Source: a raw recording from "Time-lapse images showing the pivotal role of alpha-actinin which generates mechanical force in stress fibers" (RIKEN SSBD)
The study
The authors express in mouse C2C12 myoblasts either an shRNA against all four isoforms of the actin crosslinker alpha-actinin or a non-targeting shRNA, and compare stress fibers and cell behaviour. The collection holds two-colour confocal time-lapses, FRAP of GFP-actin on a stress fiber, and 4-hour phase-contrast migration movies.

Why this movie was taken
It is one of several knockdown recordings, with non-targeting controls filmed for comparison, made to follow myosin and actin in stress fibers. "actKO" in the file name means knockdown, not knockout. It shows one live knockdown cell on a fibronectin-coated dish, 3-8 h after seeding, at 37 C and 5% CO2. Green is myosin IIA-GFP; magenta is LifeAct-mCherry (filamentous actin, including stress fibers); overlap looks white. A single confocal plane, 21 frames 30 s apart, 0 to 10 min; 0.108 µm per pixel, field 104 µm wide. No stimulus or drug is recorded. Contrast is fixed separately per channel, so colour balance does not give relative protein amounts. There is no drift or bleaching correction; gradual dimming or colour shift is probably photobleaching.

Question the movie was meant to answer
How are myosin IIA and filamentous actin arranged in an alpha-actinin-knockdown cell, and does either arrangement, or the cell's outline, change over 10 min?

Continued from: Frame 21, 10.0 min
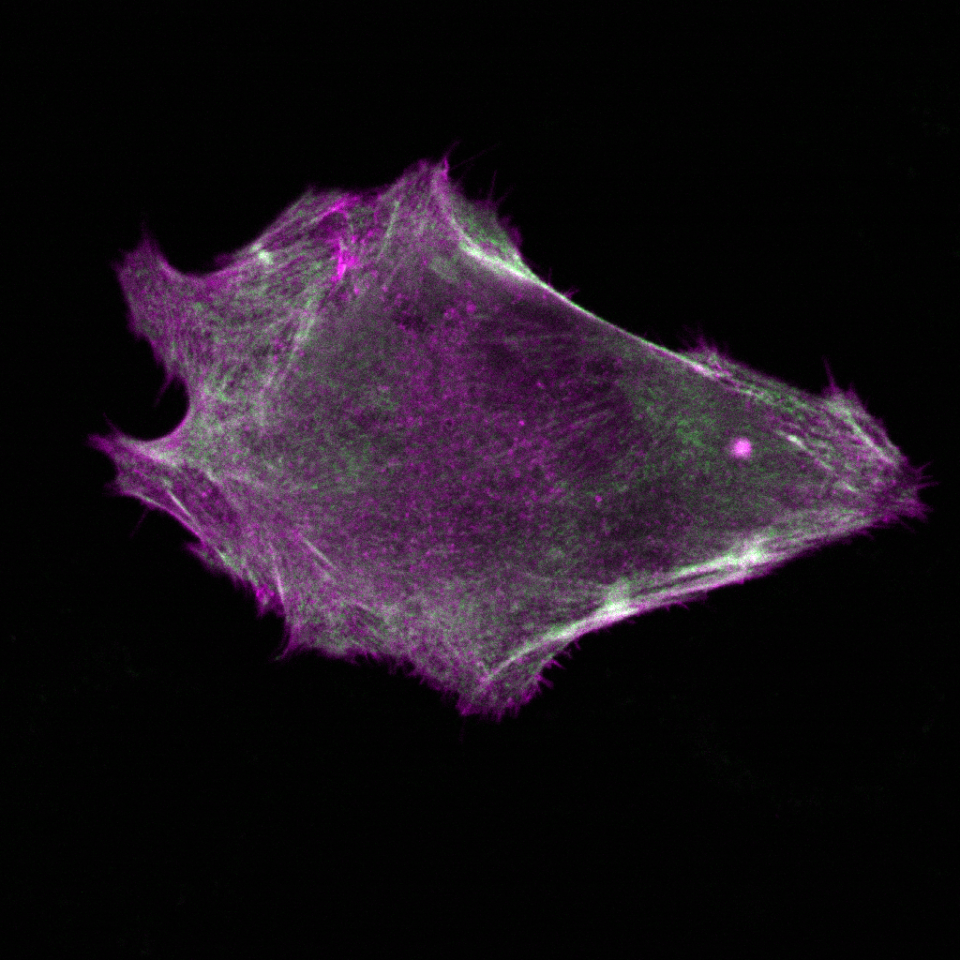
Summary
The C2C12 knockdown cell balances actomyosin pull against anchorage to fibronectin. Thick, multi-stranded cables carrying LifeAct and myosin IIA brace its two long sides and keep their course from 0 to 10 min. Its outline between the two lobes is concave, as expected of a margin under tension, and it keeps that shape throughout.

Smaller bundles turn over beneath this steady frame. The actomyosin line along the concave margin splays by 4.5 min and is no stronger than the surrounding mesh by 6.0 min. Of two short bundles in the upper lobe, one fades from the start and is lost by about 7 min; the other disperses from 6.5 to 10.0 min, leaving a myosin-rich spot. Meanwhile a new myosin IIA streak condenses near the upper corner around 5 to 6 min and extends about 5 µm by 10.0 min. Strands at the lobe border loosen by 3.0 min, then regather and persist. An inner bundle near the pointed end shortens by about 3 µm. These changes exceed the roughly 23% bleaching, and overall sharpness stays constant, so neither dimming nor a general focus shift explains them.

At the rim, spikes lengthen or withdraw, and a myosin-poor actin sheet spreads at the pointed end around 8.5 min, then partly withdraws, without moving the cell.

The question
The movie answers the question for this cell. Myosin IIA overlaps actin in thick marginal cables and in the lobe mesh, and also runs as fine streaks along the sparse, thin central fibers. The spikes and the sheet at the pointed end are actin-rich and myosin-poor. I see no clear myosin banding, though a single plane and limited resolution leave that open.

The outline hardly changes: small gains and losses are each about 1% of the cell's area over 10 min. The side cables persist, while short bundles are lost, shortened or newly formed.

Attribution stays open. Two control cells filmed the same way have many more aligned interior fibers, but three other knockdown cells also have more than this one. The bare interior is therefore not a uniform result of alpha-actinin loss, and the turnover seen here would have to be measured across many control and knockdown cells.

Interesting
1. The inner bundle near the pointed end loses about 3 µm at its interior end, mostly after 3.0 min, while its brightest myosin-rich segment moves about 1 µm toward the tip. That movement suggests contraction or slippage after release from an inner anchor, though disassembly may contribute. I am fairly sure of the shortening, less of its cause. Imaging paxillin, with bleached marks along the bundle, in control, knockdown and rescued cells would separate these.

2. The new myosin IIA streak near the upper corner appears with only weak actin contrast and then lengthens. Myosin may gather first and align actin, or actin may simply be hard to resolve in the mesh. Its growth is clear; the order of assembly is a guess. Faster imaging with a formin inhibitor or blebbistatin would test this.

3. The myosin-poor actin focus in the upper lobe persists for 10 min while changing shape. It could be a podosome-like cluster, a ruffle or an adhesion hub. Its persistence is clear; its identity is not. Z-stacks with cortactin and vinculin, plus Arp2/3 inhibition, would test this.

4. A compact round body near the pointed end carries both signals and moves steadily by about 1.5 µm while the nearby margin stays nearly still. It could be a probe aggregate, an actomyosin-coated vesicle or autofluorescent material. Its movement is clear, its nature a guess. Unlabelled cells, membrane or lysosome dyes, and staining of endogenous myosin would help.

